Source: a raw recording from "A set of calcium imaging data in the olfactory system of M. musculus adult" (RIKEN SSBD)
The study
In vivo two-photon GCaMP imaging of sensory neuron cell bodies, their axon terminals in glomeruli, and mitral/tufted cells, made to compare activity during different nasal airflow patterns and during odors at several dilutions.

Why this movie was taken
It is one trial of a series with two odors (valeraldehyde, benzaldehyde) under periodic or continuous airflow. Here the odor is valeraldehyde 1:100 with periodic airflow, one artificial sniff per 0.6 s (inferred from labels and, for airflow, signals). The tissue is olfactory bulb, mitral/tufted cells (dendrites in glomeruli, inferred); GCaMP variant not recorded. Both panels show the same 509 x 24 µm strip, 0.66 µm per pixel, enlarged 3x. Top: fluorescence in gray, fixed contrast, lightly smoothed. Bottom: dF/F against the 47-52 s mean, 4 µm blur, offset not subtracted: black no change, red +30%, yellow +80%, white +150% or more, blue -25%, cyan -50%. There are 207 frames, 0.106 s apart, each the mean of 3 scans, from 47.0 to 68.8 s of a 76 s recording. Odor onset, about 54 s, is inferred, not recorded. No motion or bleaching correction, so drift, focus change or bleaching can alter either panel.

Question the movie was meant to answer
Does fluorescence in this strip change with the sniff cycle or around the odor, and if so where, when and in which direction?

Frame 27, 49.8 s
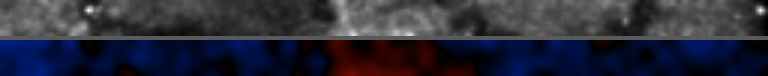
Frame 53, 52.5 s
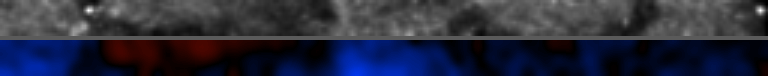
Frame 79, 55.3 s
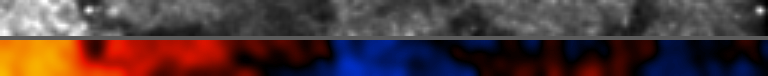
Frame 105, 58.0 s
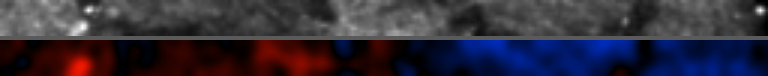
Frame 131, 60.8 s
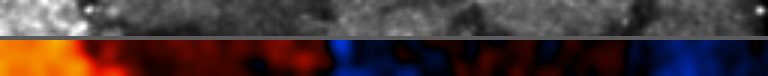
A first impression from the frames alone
Onset-only response: the late-phase tufts nearly match the end glomerulus for one sniff, then drop out while it keeps bursting. The late-phase tufts join the end glomerulus at 55.3 s and reach roughly +60% around 55.5-55.7 s, with patches close to the end glomerulus. By 56.3 s they are down to about +20%, and by 56.9-57.6 s they are near ordinary airflow levels, although the end glomerulus still bursts to about +70-80%. Per the notes, benzaldehyde drives this territory most, so one glomerulus may be a sustained responder to one odor and an onset-only responder to another. Possible causes are feedforward inhibition recruited by the end glomerulus, fast adaptation of low-affinity receptors, or an onset concentration peak that exceeds their threshold only briefly.

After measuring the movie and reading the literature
One glomerulus: brief for valeraldehyde, lasting for benzaldehyde
In one strip of a mouse's olfactory bulb, a small region responded strongly to the first two artificial sniffs of valeraldehyde and then faded while its neighbour kept firing (2 of 2 trials), yet under the same sniff pattern it kept responding to benzaldehyde (2 of 2 trials); why is not known.

What could not be tested comes first: there is no sensory-terminal signal, odor-concentration trace, dilution series or manipulation here, so no cause is shown.

What is seen: when valeraldehyde arrives under periodic airflow, the near half of a dim stretch responds along with the end glomerulus beside it, peaking at +73% and +60% on the first two sniffs in movie 142 and then fading to +39, +29, +22, +20%. The end glomerulus stays high. In 2 of 2 periodic valeraldehyde trials the near half keeps 23-26% of its early response by sniffs 5-8 and the end glomerulus 71-73%; all 30 columns of the near half agree in each trial. The first reader saw a real event but made it too abrupt: two large sniffs, not one, then a decline with a time constant of 0.8-1.0 s. The near match in size holds for dF/F only; in absolute signal the near half reaches about half to 60% of its neighbour.

In 2 of 2 periodic benzaldehyde trials the near half keeps 71-81%, so it can sustain a response. The end glomerulus then rises briefly, goes below baseline and rebounds after the odor. This is suppression rather than a mirror image of the fade. Under continuous airflow, valeraldehyde agrees in direction (0.46 vs 0.74), but benzaldehyde fades in both regions (0.35, 0.21), and these trials drift more. The odor difference is therefore claimed for periodic airflow only, in one strip, presumably one mouse.

Could the recording or display have made it? Drift during the odor is under half a micrometre. Spill-over from the end glomerulus explains at most a quarter to a third of the onset; it could account for most of the faint late remainder, so complete silence late on is possible. Averaging three scans per frame leaves the 0.1 s lag unresolved but cannot create a fade over seconds. The excerpt begins at 47 s, and the baseline is taken within it. Unsubtracted offset changes amplitudes, not these ratios. A 24 µm strip samples only part of each glomerulus.

Fading is not special to the near half: three other glomeruli fade as much or more in both periodic valeraldehyde trials. Sensory adaptation, bulbar inhibition and a falling concentration acting on different sensitivities remain open.

The source paper was not reachable. PMC8059884, which I opened, already describes transient and sustained responses that vary with the glomerulus-odorant pair. What is left is a reproducible new example, from two trials per odor.

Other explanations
Tests that could not be run: sensory-terminal imaging in these glomeruli, an odor-concentration trace, other dilutions, silencing of G0 or of inhibition. Without them no mechanism is shown.

1. Scattered light from G0 as the source of the onset response: about 3%. Bound 15% of G0's signal predicts 0.05; measured 0.20 and 0.15. After subtracting that bound the early response stays (0.130, 0.105) and the fade becomes steeper (0.05, 0.06). Scatter could therefore explain the late remainder but not the onset. Out-of-focus signal from another glomerulus above or below is not excluded.
2. Odor overshoot, or uptake and clearance in the nose: about 25%. For: almost every region fades. Against: G0 keeps 0.71-0.73 in valeraldehyde, and which region lasts changes with odor. A more sensitive or saturated glomerulus would also do this, so it is not excluded.
3. Inhibition recruited by other glomeruli: about 25%. For: in periodic benzaldehyde G0, G2, G3 and G4 go below baseline late, and G0 rebounds after the odor. Against for L-near: G0 is already strong on sniffs 1-2 when L-near peaks; L-near never falls below its pre-odor mean during valeraldehyde; PMC8059884 found calcium suppression nearly always accompanied by reduced glutamate.
4. Motion, focus, bleaching: under 3% in periodic trials; more weight in the continuous ones.

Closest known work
Nearest, PMC8059884 (opened): glutamate imaging on mitral/tufted dendrites with artificial inhalation. Same: onset transients and sustained responses, differing between glomeruli for one odorant and within one glomerulus across odorants, with more adaptation at the highest concentration. Differs: glutamate mainly, other odors, large sample, some evidence on mechanism. What is left as new: only this odor pair and pair of regions, in calcium.
PMC5719977 (opened in passages): mitral cell bodies adapt during 40 s odors, stronger responses adapting more; attributes the initial phase mostly to sensory neuron adaptation. Differs in timescale and has no two-region comparison in the passages read.
PMC3610170 (opened in passages): mitral/tufted calcium with a sniff-number-dependent amplitude; no matching comparison seen in the passages read.
PMC6597857 (abstract only): artificial inhalation across bulb cell types.
PMC11908152 (abstract only): heterogeneous mitral/tufted glomerular concentration responses.

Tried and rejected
Gray-panel dF/F as the amplitude: rejected, since it exaggerates (panel = 0.66 x gray in G0, 0.52 x in L-near, movie 142). First automatic odor onset caught the last air sniff in 142; reset by hand. Peak-based late/early ratios (L-near 0.30, 0.34) include the ordinary airflow peak, so baseline-corrected means are now preferred. Ratios with a near-zero early denominator (for example G3 in 138) are not used. Dark strip below L-near as a scatter control: too dim and follows its neighbours. First drift script failed, redone in a check. Truncated continuous-trial printouts redone in a check. My earlier wording that the pattern 'reverses' between the two regions was too strong and is withdrawn. The late-phase label for airflow was not tested.

